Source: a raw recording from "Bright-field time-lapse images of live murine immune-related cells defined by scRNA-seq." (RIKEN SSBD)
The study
Single live mouse cells were filmed in bright field, then isolated by an automated cell picker and profiled by single-cell RNA sequencing, which gave each cell its type. One set covers three cell lines (T cell, leukemia, hematopoietic progenitor); the other covers primary peripheral blood mononuclear cells (CD4+ T, CD8+ T and B cells).

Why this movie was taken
It is one of many single-cell recordings in a collection that pairs label-free movies with a sequencing-based cell type. It was not chosen for any event and may be uneventful. The cell is a primary blood B cell. No treatment, stimulus or control is recorded; medium, temperature and substrate are unknown. Greyscale transmitted light, one focal plane, Nikon Ti2-E inverted microscope, 20x objective; brightness is optical contrast and depends on focus, not a reporter. 30 frames, 1 min apart, 0 to 29 min. The field is a 32 x 32 µm crop, enlarged 4x (bicubic) to 400 x 400 px (0.08 µm per pixel), with fixed contrast and no frames dropped or averaged. The crop appears re-centred on the cell in each frame (inferred), so travel cannot be measured. Any other cell in view is of unknown type.

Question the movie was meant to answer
What do the shape, outline and internal texture of this cell look like over 29 min, and do they change?

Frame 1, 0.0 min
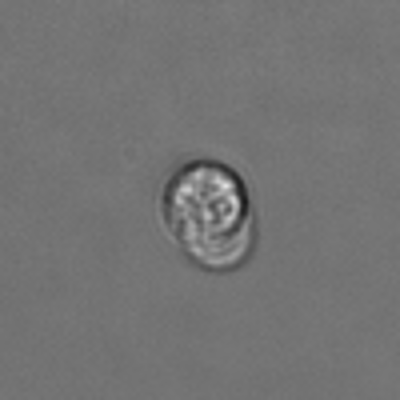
The subject is a primary mouse B cell from blood, typed afterwards by its RNA. A resting B cell is a small lymphocyte: a large nucleus with clumped chromatin nearly fills it, leaving a thin rim of cytoplasm with few organelles. Beneath the membrane, an actin-myosin cortex linked by ERM proteins holds it round; in resting lymphocytes much of the ERM is already active and bound to the membrane (PMC7073024). In other work, lymphocytes polarise when this cortex loosens locally, pushing out a protrusion at one side and sometimes a contractile uropod at the other. With no recorded stimulus, this movie asks only whether one B cell's shape and texture hold steady for 29 min.

Two small lymphocytes probably overlap here. The crisp round body is about 7 µm across, and the paler lobe beside it also follows a circle of nearly 7 µm whose edge continues across the body, giving a total length of about 9.5 µm. The paler rim of the second cell suggests that it sits at a different height. The mottling in the body may therefore mix chromatin and organelles from both cells. A broad bleb or leading protrusion of a single B cell would look similar in one frame; rapid growth or retraction of the lobe would favour it.

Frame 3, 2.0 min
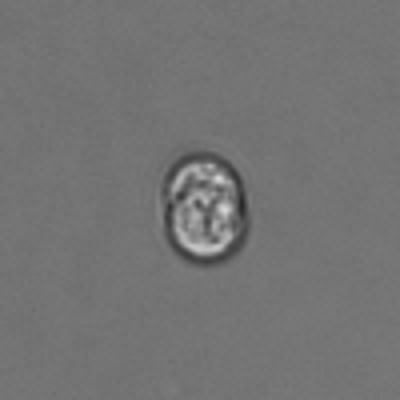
The two overlapping lymphocytes are exchanging heights rather than one cell extending or retracting a lobe. Their overall length stays near 9.5–9.8 µm and each keeps a diameter close to 7 µm, but within two minutes the paler cell gains a sharp rim and a mottled interior while the rim of its partner weakens. By 2 min they look nearly equal and form an oval with a shallow waist. A pair rolling slowly, one cell rising as the other sinks, would do this, and so would two loosely attached cells settling.

The pair is also travelling. Measured against the fine fixed background, it moves roughly 10 µm/min along a line close to its own long axis. Other lymphocytes in this collection drift the same way for long stretches, so the pair is probably being carried passively by the medium rather than crawling. A single polarised cell squeezing its nucleus through a waist remains possible, but the constant size of both rounded parts speaks against it.

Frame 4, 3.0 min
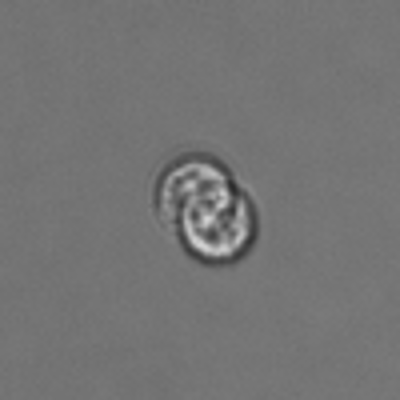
The two lymphocytes swing relative to each other and their outlines now separate clearly. Within a minute, the shallow oval opens into two rounded units, each about 7 µm across and so lymphocyte-sized, with a sharp cleft on one flank and a broad one on the other. The rim of the crisper cell continues inward across its neighbour, as expected if one lies partly over the other.

The axis joining them turns by about 25° while the total length rises only slightly, to about 10 µm, which fits two attached cells rocking around their contact as the pair drifts on at about 10 µm/min. Lymphocytes can stick through integrins such as LFA-1 binding ICAM-1, but adhesion here is a guess. The mottling has rearranged in both units, through rotation, focus or active shape change. A single, deeply cleft, polarised B cell remains possible; complete separation would settle it.

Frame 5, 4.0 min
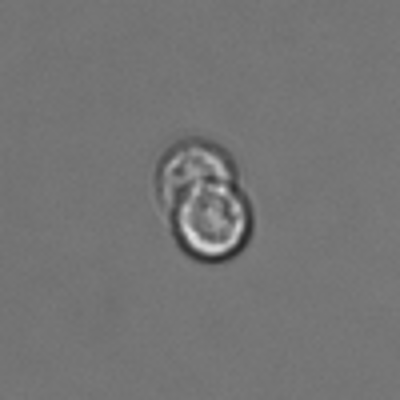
The two lymphocytes are sliding apart slightly while swinging back, which strengthens the doublet reading. In one minute the pair lengthens from about 10 to 10.6 µm and the distance between their centres grows from about 3.0 to 3.6 µm, while each cell stays about 7 µm across, so their overlap shrinks rather than either cell growing. Their shared axis turns by about 15°, the opposite way to the turn a minute earlier. The lower cell's edge can now be followed almost all the way round, including across its neighbour. A single cell squeezing through a waist should not show such an internal boundary, though a deeply folded one is not fully excluded.

The lower cell's interior has become smoother as the overlap shrinks, so some of the mottling was probably two cells seen through each other. Its rim keeps sharpening while the neighbour's softens, continuing the trend since the start, as if their heights are still diverging. The lower cell tapers toward the contact, perhaps because adhesion or a small protrusion still holds it there. Active crawling and passive rolling both remain possible, though the pair's steady drift favours the passive one.

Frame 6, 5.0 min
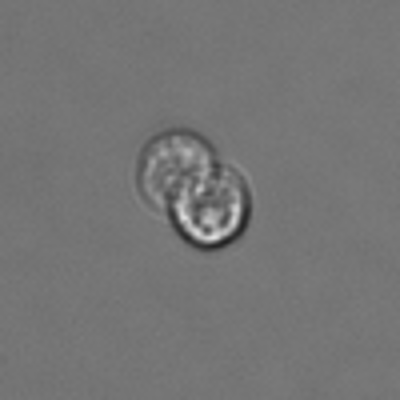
The two lymphocytes swing around their contact again while still easing apart. Their shared axis turns by roughly 20° in a minute, reversing the previous minute's turn, and the pair reaches about 11 µm, with centres nearly 3.9 µm apart and each cell still about 7 µm across. Alternating turns look more like rocking about a shared contact than steady rolling in one direction. That they still overlap suggests they are attached, though two cells simply drifting together and resting on one another could also rock this way.

The lower cell has lost its taper, and its shoulder beside the contact has rounded out. That could mean a cortical protrusion relaxed or the cell turned to show another side, so it is weak evidence for active crawling. Its edge across the neighbour is now broken up by mottling, while the upper cell's rim can be followed partly into the overlap, leaving it unclear which lies on top. The upper cell's interior now looks more evenly granular, probably through rotation or a height change shifting its focus, rather than chromatin remodelling within a minute.

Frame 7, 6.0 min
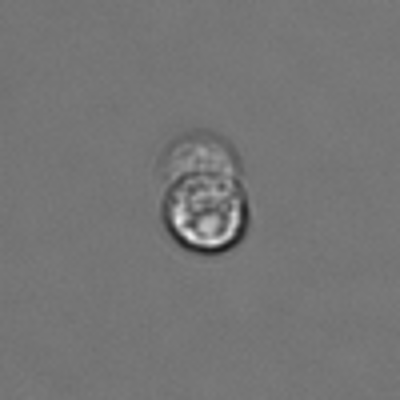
The two lymphocytes swing back about their contact, and their heights keep diverging. Their shared axis turns by roughly 30° in a minute, opposite to the turn before, while their centres draw closer in projection, from about 3.9 to 3.3 µm, shortening the pair from about 11 to 10.5 µm. The upper cell's rim and granules fade sharply as the lower cell's rim grows still stronger, continuing a seesaw that has run since the start. A nearly transparent cell loses contrast whenever its height changes relative to the focal plane, including on reaching focus, so fading alone does not say which way it moved. Lost contrast could also mean a swelling, leaky cell, but it shows no clear enlargement; if its rim sharpens again, leakage becomes unlikely.

The lower cell is now nearly circular, just over 7 µm across, with its edge traceable almost all the way across its neighbour. That is the strongest evidence yet for two separate cells. Its fine mottling is concentrated in and near the overlap, where both cells' contents superimpose, while a smooth rounded patch persists beyond it. Neither cell shows a clear protrusion, so passive rolling and rocking explain the motion as well as active crawling.

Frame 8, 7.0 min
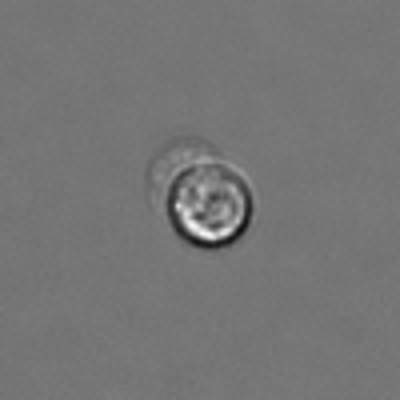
The two lymphocytes swing once more, and one is tucking further behind or over the other. The axis between their centres turns by about 30°, undoing the previous minute's turn, so this is a back-and-forth rocking and not a steady pivot. The fainter cell's exposed part narrows to a crescent, and the pair shortens to about 10 µm with centres just under 3 µm apart, so the overlap is deepening. Because the crescent's curvature still fits a cell about 7 µm across, tilting explains its narrowing better than shrinkage. Its further fading supports a continuing change in height, though a pale, leaky cell remains possible. The pair still drifts at about 9 µm/min.

The sharper cell now has a nearly complete circular outline a little over 7 µm across, making a single deeply cleft cell very unlikely. Its roundness suggests fairly even cortical tension, with no visible protrusion to power crawling. The smooth patch has given way to mottling that extends beyond the likely overlap. My 6 min emphasis on superimposed contents was therefore too strong: some texture probably belongs to this cell's own chromatin or organelles, brought into view by rotation or a small height change.

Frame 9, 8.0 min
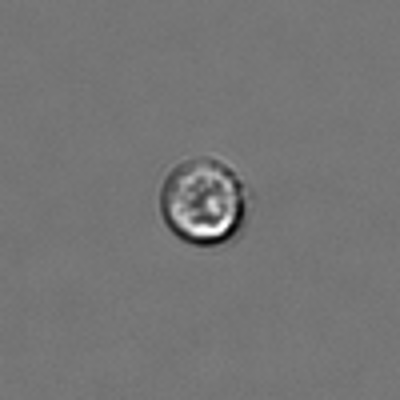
The visible lymphocyte slows abruptly, just as its partner disappears. After drifting at about 7–13 µm/min, it moves only about 3 µm in this minute, so it has probably begun to touch and hold the substrate, although a lull in the flow would also slow it. The partner's pale crescent vanishes while the visible cell stays about 7 µm across. Engulfment or fusion is therefore unlikely, since gaining a whole cell should enlarge it.

Two fates for the partner fit. It could have become stacked almost directly above or below, continuing the deepening overlap. Or it could have come loose and kept drifting as its neighbour slowed, which would carry it across and past the visible cell. The rim is broken along one shoulder with a very faint trace just outside it, on the flank facing the direction of drift, where a partner slipping past would emerge. A leaky cell fading completely also remains possible. A second outline reappearing would support stacking. The dark patches inside have rearranged too, but with another cell possibly in the light path, they cannot be read as this cell's chromatin changing.

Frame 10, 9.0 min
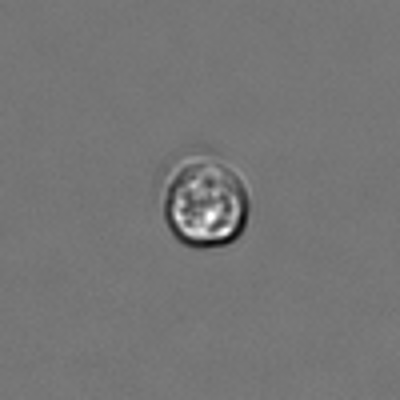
The visible lymphocyte keeps slowing, now to just over 2 µm in a minute, as expected if it is gaining a hold on the substrate; a change in flow is not excluded. The cell does not lengthen: its rim measures about 7.1 by 6.8 µm. Its edge is soft on the side facing back along its drift and crisp on the other, and the crisp side has flattened over a few micrometres. A cell anchored at one place and tilted would show such a contrast between ends, and local deformation of its cortex could flatten the edge.

A faint, broad arc lies about 1.5 µm outside the rim at the softer end. That could be a thin protrusion or fold of this cell, or the partner's edge if it is still stacked there; diffraction from a tilted cell could contribute. The broken shoulder has closed into a continuous rim and the faint trace outside it has gone, so any partner that was slipping past there is no longer seen. The interior has become more finely mottled right up to the softer end. Rotation, focus or a partner's contents explain this more easily than chromatin reorganising within a minute. The still-empty surroundings leave the partner's departure possible.

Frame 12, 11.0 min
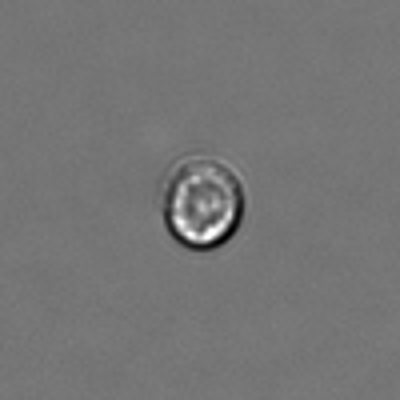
The visible lymphocyte has stopped travelling. It now moves no more than about 0.5 µm per minute, so it is probably held by the substrate, through adhesion molecules or simple sticking; the movie cannot say which. It rounds up and then becomes a mild oval, with no clear sign of its partner. By 10 min its flattened side has relaxed into a nearly circular outline about 7 µm across. By 11 min it measures roughly 7.4 by 6.5 µm. So the flattening was transient, as expected if an elastic cortex recovers its shape, while a slightly offset partner could also stretch the outline.

The same end, facing back along the earlier drift, stays soft-edged throughout, suggesting a lasting tilt or height difference and little turning of the cell as a whole. The scattered mottling becomes a darker central patch inside a paler margin. This may show the nucleus and surrounding cytoplasm more clearly, but refraction at the cell edge or a stacked partner could also produce it.

A pair that had been rocking widely every minute has shown no second outline for several minutes, which makes the partner's departure at least as plausible as stacking.

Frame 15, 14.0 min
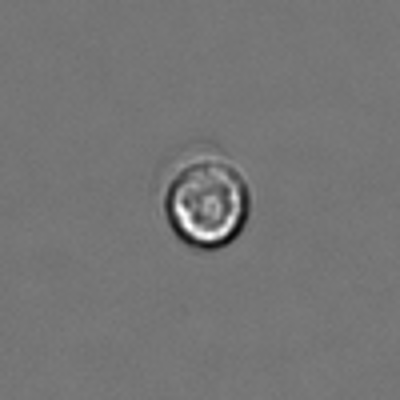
The visible lymphocyte keeps its size and place and returns toward a round shape, so it is neither swelling nor crawling. Its mild oval of about 7.4 by 6.5 µm becomes roughly 7.1 by 6.8 µm by 14 min. A slight angular corner appears on its lower flank at 13 min and smooths out within a minute, consistent with a small cortical deformation relaxing.

The central mottled patch and paler margin persist while the granules inside rearrange. The soft end keeps facing the same way to within about 15°, so the cell as a whole is not tumbling; the granules more likely move within it or pass in and out of focus as its height shifts slightly. Edge refraction could still create the margin.

A faint arc outside the rim swings partway round to one flank at 12 min, then lies about 1.5 µm beyond the soft end again by 14 min. A thin protrusion or fold of this cell that spreads and shifts would do this. In another B cell of this collection, a thin, faint lobe bulges past the dark rim of a single cell. A hidden, out-of-focus partner remains possible because no second outline is resolved. Diffraction alone fits less well, since round B cells here carry a ring all the way round and not a one-sided arc.

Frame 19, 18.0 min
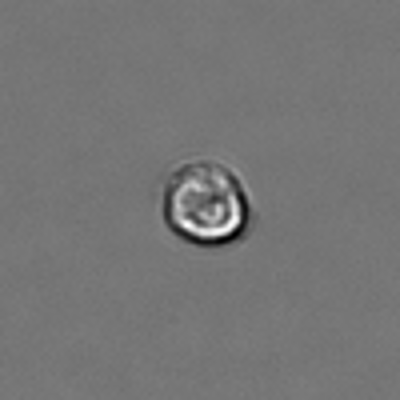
The visible lymphocyte stays in place and keeps its size, about 7 µm across, while its edge deforms briefly and repeatedly. One flank flattens at 15 min, the cell is nearly round at 16 min, and by 18 min it is angular with a straighter lower flank. Changes this quick and reversible fit an elastic cortex contracting locally or being pulled at its attachment. The soft end still faces the same way, so turning of the whole cell is a poorer explanation; no elongated front or uropod forms.

The faint outer arc behaves like a shifting, thin extension of the edge. It lies about 1.7 µm beyond the rim at the soft end at 15 min, moves toward one flank by 16 min, then sits just outside a gap in the rim there at 17 min. By 18 min the gap has closed, and a small smudge lies outside the opposite flank. A bleb or fold that forms where the cortex is interrupted and then settles back could explain this. A hidden partner's edge crossing the rim could look similar but would have to jump from flank to flank. Neither is resolved, and the rearranged granules cannot distinguish them.

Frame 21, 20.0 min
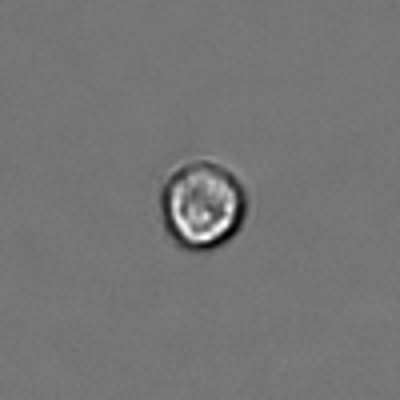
The visible lymphocyte stays in place and keeps its size, then forms a blunt taper at one end. At 19 min its soft end almost loses its rim while the opposite end stays crisp. By 20 min the rim is nearly continuous all the way round, but it remains weakest at the same end as before, so the cell's tilt or height difference has lessened without changing direction. A lasting asymmetry of this kind suits a cell fixed at one place. A membrane break is an unlikely cause, since the cell neither swells nor pales.

The smudge beside the cell at 18 min is gone a minute later, and no second outline appears. This slightly favours a single cell now, though a well-aligned hidden partner is not excluded.

The outline is rounded at 19 min, then lengthens slightly to about 7.3 by 7.0 µm as two straighter flanks meet at the taper, which lies opposite the soft end. Local cortical contraction or a weak attachment could draw the cell out this way. Earlier corners relaxed within a minute, so this is not yet a uropod.

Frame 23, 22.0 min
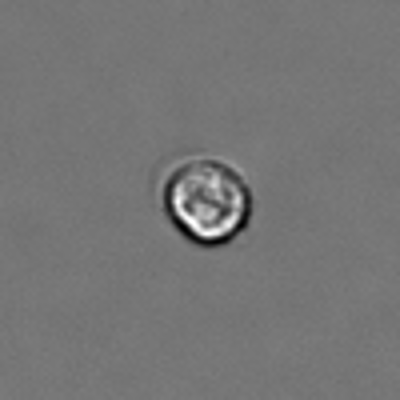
The visible lymphocyte loses its taper within a minute, so it was a passing deformation and not a developing uropod. By 21 min that end is rounded and one flank is slightly flattened, with a fuzzy edge. By 22 min a neighbouring flank is straight and meets a blunt corner, again roughly opposite the soft end, with a small kink in the rim to the other side of the corner. The cell stays close to 7 µm across and within about 1 µm of its place each minute. Brief cortical contractions, or pulling at a fixed contact, could produce this; a partner pressing on the cell is also possible.

At 22 min a faint arc returns about 1 µm outside the rim, along the soft end and the shoulder next to the straight flank, after little trace at 20–21 min. A thin protrusion or fold that comes and goes at one end of the cell fits this, and it adds little for or against a hidden partner. The interior changes from a granular centre to a pale patch bordered by a dark band, more probably through internal movement or focus than chromatin remodelling.

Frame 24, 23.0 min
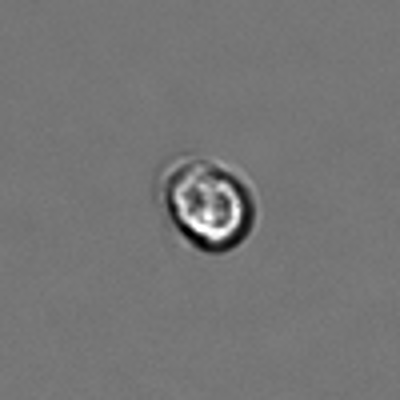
The visible lymphocyte stretches into an oval within a minute, from nearly round at about 7 µm to roughly 7.8 by 6.3 µm, while staying in place. Lengthening while narrowing fits a change of shape or viewing angle better than swelling. The straight flank persists, but the blunt corner and the small kink in the rim have gone, so those were again short-lived.

One end of the long axis points toward the soft side, where the outer arc is clearer and the rim is faint and interrupted. A cell that extends a thin edge there while its body elongates would produce this combination, perhaps where the cortex has loosened; another single B cell in this collection shows a similar faint lobe beyond its rim. A partner cell sliding slightly out of alignment could also do it. However, the rim thickens elsewhere and a thin halo appears along one flank, so a tilt or height change contributes.

The interior now shows two dark patches split by a pale band. With no furrow, this is not evidence of division; focus, internal movement or overlapping contents explain it more easily.

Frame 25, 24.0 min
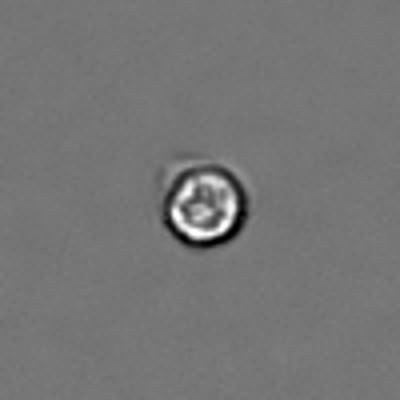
The visible lymphocyte recoils from its stretched form within a minute, going from about 7.8 by 6.3 µm to nearly round at roughly 6.9 µm. An elastic cortex restoring its shape would do this, but so would an elongated cell standing up on its attachment, or a partner slipping back into alignment. No elongated body or uropod has survived from one minute to the next, although the weaker rim and outer arc have kept to the same side for three minutes, which hints at a stable front-to-back difference.

The rim at the soft end is now continuous, while a faint, broken arc persists a little over 1 µm beyond it on the same side. A closed dark rim does not rule out a protrusion: in another B cell of this collection a thin, pale lobe lies outside a complete rim. A thin membrane fold or lobe, an out-of-focus partner or the cell's tilt could each leave such an arc; none is resolved.

The two dark patches have merged into an irregular dark band around a paler centre, which further weakens any reading of division and fits refocusing or internal movement.

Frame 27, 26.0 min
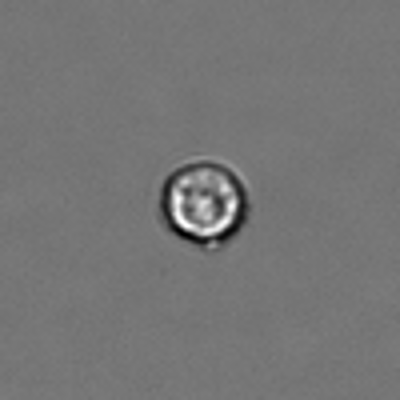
The visible lymphocyte stays compact and in place, but by 26 min a small knob, roughly 1 µm across, sits on its rim where none was visible a minute earlier. It lies nearly opposite the soft end. It could be a small bleb, where the membrane lifts off the actin cortex and fills with cytosol; in other cells bleb retraction takes about 1–2 min (PMC4632591). It could also be the tip of a small contractile rear or a strand holding the cell: another B cell in this collection shows a knob opposite a thin, pale lobe. A tiny vesicle or debris would look the same. The cell neither swells nor pales, so a lone knob is not evidence of death.

On the soft side, the faint arc stays over 1 µm from the rim at 25 min and spreads along a straightened flank, then gives way to a thin halo by 26 min as the cell rounds up at about 7 µm. A thin membrane fold settling back fits this, as does a change in tilt. A hidden partner would have to realign almost perfectly, so that reading weakens. The central patch persists while its granules rearrange.

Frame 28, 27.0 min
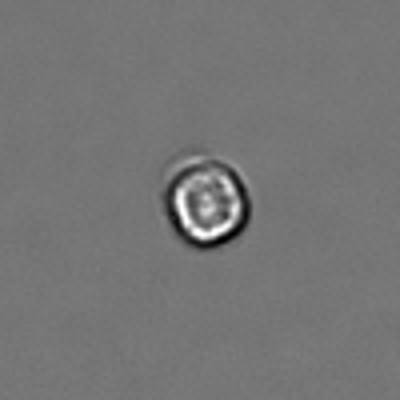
The visible lymphocyte loses its small knob within a minute and becomes angular. Its outline goes from nearly circular to roughly 7.3 by 6.7 µm, with straighter flanks meeting at a blunt corner close to where the knob sat. A bleb whose membrane is pulled back as actin and myosin reassemble beneath it would disappear this quickly, and local contraction could flatten the neighbouring cortex. A vesicle drifting off would also remove the knob, so retraction is only a possibility.

At the other end, the faint arc returns about 1 µm outside a rim that remains closed. Its quick return means my 26 min view that a fold had settled back was premature, and the loss of the arc then was weak evidence against a hidden partner. Yet the arc and corner again sit at opposite ends of the same axis, as at 22 min, and the cell has not moved. That repeated arrangement fits one attached cell with a thin edge at one end and a contracting rear at the other; tilt or a partner remains possible. The central mottled patch persists as a more oval shape inside its paler margin, probably through focus or internal movement; the cell shows no clear swelling.

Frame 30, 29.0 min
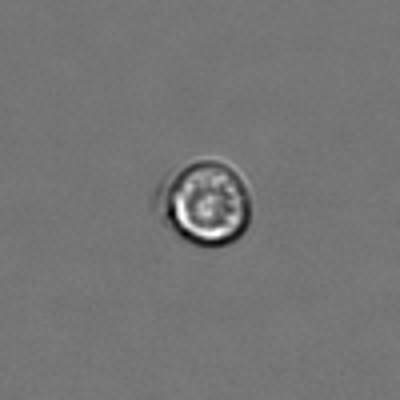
The visible lymphocyte loses its corners and ends the movie compact and rounded, so the angular shape at 27 min was another passing deformation. It becomes a smooth oval of about 7.2 by 6.6 µm at 28 min, with a thin, uneven rim at the soft end. By 29 min that rim is continuous and the cell is slightly rounder. Elastic cortical recovery would explain both.

A small dark knob, under 1 µm, appears on one flank at 29 min, with a faint streak just outside it. It could be a new bleb, a fold meeting the rim, or an attached particle; the movie ends before its fate is known. The arc's shift toward that flank still cannot separate a fold from a hidden partner or tilt.

The granules rearrange again around the persistent central patch. Since it stopped drifting at about 9 min, the visible cell has wandered only about 5 µm in all, and its weaker edge has faced the same way throughout. It shows no sustained swelling, elongation or division, only brief changes in edge and texture on a body that is probably attached and slightly tilted, or weakly polarised. The partner's fate remains unresolved.

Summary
A resting B cell is a small lymphocyte whose actin-myosin cortex holds thin cytoplasm around a large nucleus; local changes in cortical tension can deform it. Here two overlapping lymphocytes, each about 7 µm across, drifted together at about 7–13 µm/min for the first 7 min. Their shared axis rocked back and forth by 15–30° each minute from 3 to 7 min, while one cell's rim steadily sharpened and the other's faded, as if their heights were diverging. Between 7 and 9 min the sharper cell slowed and then stopped, and its partner vanished. The partner may have drifted on, or moved above or below its neighbour; fusion or engulfment is unlikely because the remaining cell did not enlarge. From 9 to 29 min that cell stayed within about 5 µm of one place, probably attached, and near 7 µm across. It passed through brief ovals, corners and flattened flanks, including a 7.8 by 6.3 µm stretch at 23 min that was lost by 24 min. Elastic recovery and weak cortical contraction could explain these; free turning fits less well, because the same end stayed soft-edged throughout. It formed no lasting elongated front or uropod, did not divide and showed no sustained swelling.

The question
The movie answers partly. The visible cell is round to mildly oval with a mostly smooth rim that is always weaker at one end. Its outline changes within minutes but repeatedly returns to a compact form (10, 16, 24 and 29 min). Its interior is granular, usually with a darker central patch inside a paler margin; the patch may be the nucleus, but edge refraction could contribute. The granules rearrange between frames, and focus or movement within the cell explains this more easily than chromatin remodelling. The largest early change, at 0–8 min, reflects two cells shifting rather than one changing shape. Because cells were picked after imaging, the remaining cell is the more likely B cell, but without labels or depth the movie cannot prove it or exclude a hidden partner.

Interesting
1. The drifting pair rocked about its contact, and one cell sharpened as the other faded (0–7 min). This could be integrin adhesion, or chance contact while rolling near the substrate. I am fairly confident of two cells, but not of adhesion. Three-dimensional imaging with membrane dyes, with and without LFA-1 blockade, would test it; checking the sequencing profile for a doublet would show whether both cells were collected.

2. The visible cell stopped just as its partner disappeared (7–9 min). It may have stuck to the substrate while the partner was carried on, or the local flow may have stopped. I am confident that the cell halted relative to the background, but not of the cause. A wider view that includes neighbours, with bead tracers and an integrin-blocking antibody, would separate these.

3. For the next 20 min the soft end kept facing back along the earlier drift. A faint arc recurred mostly on that side (14–15, 22–25 and 27–28 min), with a corner or knob at times opposite (20, 22, 26 and 27 min). This could be weak polarity in one attached cell, with a thin edge in front and a contracting rear; a tilted cell, slanting illumination or a hidden partner could also contribute. Another B cell in the collection shows a pale lobe and an opposite knob on a single body, so I lean modestly toward one cell. A focus series with membrane and actin labels, plus myosin inhibition, would test it.

